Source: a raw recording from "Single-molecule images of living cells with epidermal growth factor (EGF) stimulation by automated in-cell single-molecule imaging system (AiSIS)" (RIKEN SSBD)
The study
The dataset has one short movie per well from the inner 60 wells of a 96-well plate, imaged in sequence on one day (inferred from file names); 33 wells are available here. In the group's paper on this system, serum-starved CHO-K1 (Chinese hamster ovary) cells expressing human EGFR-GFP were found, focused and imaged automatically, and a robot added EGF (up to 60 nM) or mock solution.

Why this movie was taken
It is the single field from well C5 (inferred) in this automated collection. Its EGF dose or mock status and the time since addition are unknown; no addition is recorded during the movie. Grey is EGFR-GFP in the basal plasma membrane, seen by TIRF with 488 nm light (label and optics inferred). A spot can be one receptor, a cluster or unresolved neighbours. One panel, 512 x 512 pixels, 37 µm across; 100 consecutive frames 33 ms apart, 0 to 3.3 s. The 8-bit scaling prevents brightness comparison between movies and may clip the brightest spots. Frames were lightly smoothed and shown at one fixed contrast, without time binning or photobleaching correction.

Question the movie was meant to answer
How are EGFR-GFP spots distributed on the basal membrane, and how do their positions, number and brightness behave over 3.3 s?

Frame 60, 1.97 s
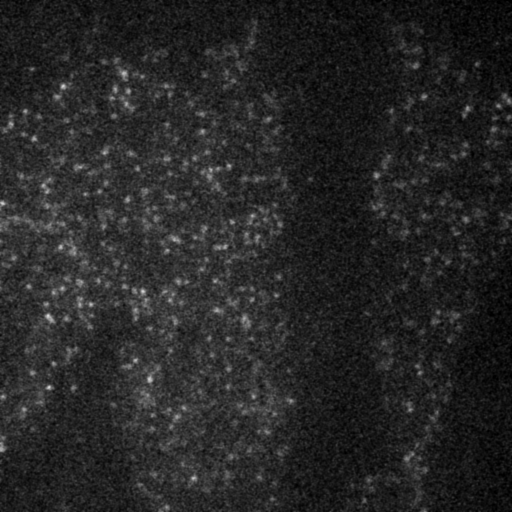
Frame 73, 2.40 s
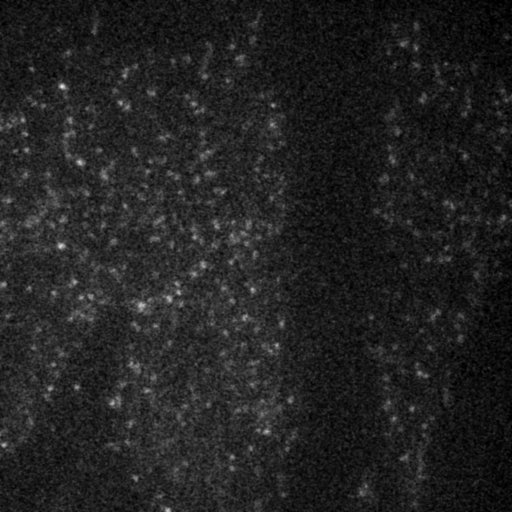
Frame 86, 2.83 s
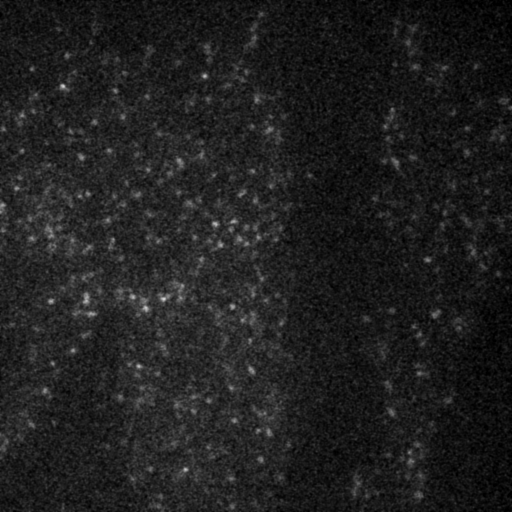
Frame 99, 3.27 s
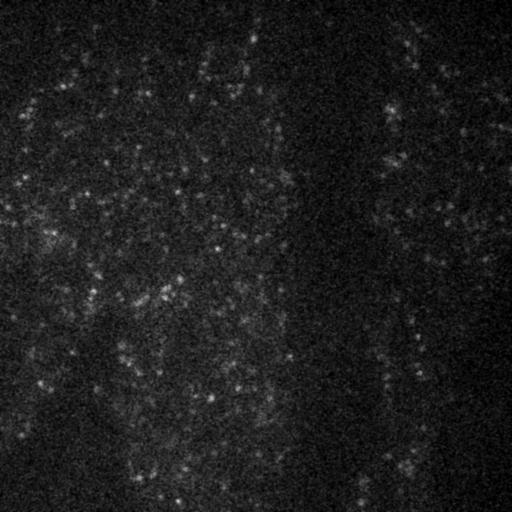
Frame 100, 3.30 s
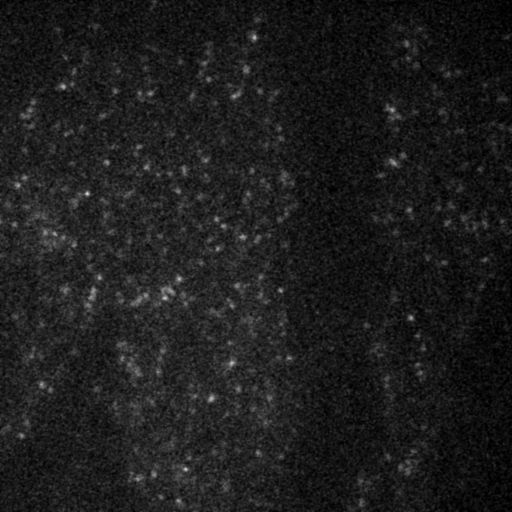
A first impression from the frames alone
A receptor band above the notch hardly fades while the membrane beside it does. Seen: scattered spots gather from about 2.2 s into a diagonal chain (2.40-2.63 s), which becomes a flatter, wavy band from about 2.73 s and lasts to 3.30 s while its beads rearrange. Measured in the notes: the site loses under a tenth of its signal after 2.0 s, against about a third in the adjacent interior. Inference: bleaching should hit both, so the band either gains unbleached receptors, moves closer to the glass, or holds receptors on a doubled membrane such as an edge fold. The change of shape within about 0.1 s suggests moving membrane or exchange of its receptors, not a rigid scaffold.

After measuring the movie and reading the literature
A receptor line that stops fading
In one cell area of one movie, a 5-micrometre line of fluorescent growth-factor receptors stopped fading for the last 1.6 seconds while the membrane beside it lost about a third; chance alone seldom makes such a line, but what keeps it bright is untested.

What is untested comes first. The cause needs a membrane dye at two TIRF angles and other cells; neither exists here. This is one line in one movie, and no other could be opened.

What is seen: just right of the notch, a patch of receptors stops dimming. From frames 51-60 to 81-100 it keeps 97% of its signal, while four of four neighbouring masks keep 65-71%. It had faded by almost half before, and a few of 588 other placements retain as well, so slow fading alone is not unique. Bright spots (0.87 kept against 0.60 elsewhere) and fine texture (1.34 against 0.64) agree, so smooth background did not make it. Single frames show the chain and the later band, so averaging did not make it; drift and saturation did not either. The deposited movie is smoothed and scaled, which can merge neighbouring spots but not create a line several micrometres long (inference).

Is it chance? A broad-band test says it could be. A narrow-line test, chosen after that failed, puts the strongest line of the cell area at this site in three late windows, and none of 160 simulations of bleaching random walkers matched its persistence or mean score (highest 5.34 against 5.93, and 5.57 against 5.85). One simulation beat it in a single window, three had equal retention at their strongest line, and the simulated texture was more contrasted than the real one. I take chance as disfavoured, not excluded.

What could keep it bright? Membrane at the cell's free edges also keeps its spots: at the notch margin bright spots keep 77-117% within 12 px against 64% at 20-40 px. That suggests supply of unbleached receptors from membrane outside the evanescent field. But most of the band is 3.4 um or so from the notch and does not fade faster with distance, and no step in fading marks a hidden border. So the visible edge does not explain it; an internal fold or hidden border might. Spots stay numerous and bright, which favours supply, but membrane nearing the glass is not excluded. Receptors are not slower there and do not move along the line, against a scaffold or track.

The source-paper passages I read report no such line. Topography making apparent clusters is known (PMC11217499), and so is refilling of bleached membrane (PMC10257147). What remains new is a single reshaping line that outlasts the bleaching around it.

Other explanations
Membrane moving closer to the glass, about 20%. For: spot signal and haze stay high. Against: nearer spots should bleach faster (inference). Not separable here. | Chance gathering of diffusing receptors, about 15%. For: broad-band contrast 2.0 is ordinary for the densest simulation (mean maximum 2.04), with lower densities giving more, and 4.6% of placements retain as well relative to flanks; retention of 1.12 at the strongest line was reached by 3 of 160 simulations; one single window reached z 6.30. Against: 0 of 160 matched the persistence or mean late line score. The narrow kernel was chosen after the broad one failed, so 0 of 160 is not a clean p value. | EGF-driven slowing, clustering or a scaffold, about 5%. Against: late band step median 1.31 px, not smaller than 1.15 and 1.07 elsewhere; no preferred motion along the line (variance 2.74 along, 3.01 across). Treatment unknown; linking crude. | Artefact (drift, clipping, averaging), under 5%: checks. | Remainder: other causes.

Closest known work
Nearest opened: PMC11217499 (passages): membrane topography makes randomly spread membrane molecules look clustered, including in TIRF; same kind of cause, but other proteins, and the passages show no line outlasting bleaching. PMC10257147 (opened, passages): unbleached membrane molecules diffuse into a bleached region; same supply principle, but with a deliberate aperture and dark recovery. PMC6076334 (opened, passages): same probe and system, no local fading. PMC4648588 (not opened; abstract only): EGFR immobile states in clathrin pits; other scale. Left as new: only a reshaping line of EGFR-GFP that stops fading, seen once.

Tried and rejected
Corrections from this check. (1) My first border map counted the notch as cell and so put the band 87-138 px from its border; redone with the notch marked. The earlier statement that the band matches edge values because it begins at the notch is narrowed. (2) I had quoted 5.5 as the highest late simulated z of; it is 5.58 for that kernel, 5.85 with earlier windows, and 5.90 late (6.23 earlier) for the narrowest kernel; the 5-px kernel gave real 4.98, 5.50, 5.35 against up to 5.29, so one window was not exceptional. (3) Part of the edge mean could be background that is not removed: outside the cell within 10 px T/E is 0.53 and T/M 0.89, so edge retention now rests on spots too. The band's T/E is not better than all of its surroundings: 6.6% of placements equal it. Apex arc spots are erratic (0 within 6 px, 1.25 and 2.50 beyond; 290-559 px) and not relied on. Simulations have higher contrast than the data (0.76-1.0 against 0.47-0.51), so the match is imperfect. A kymograph ridge shift of about 10 px over frames 80-100 was not read as flow.

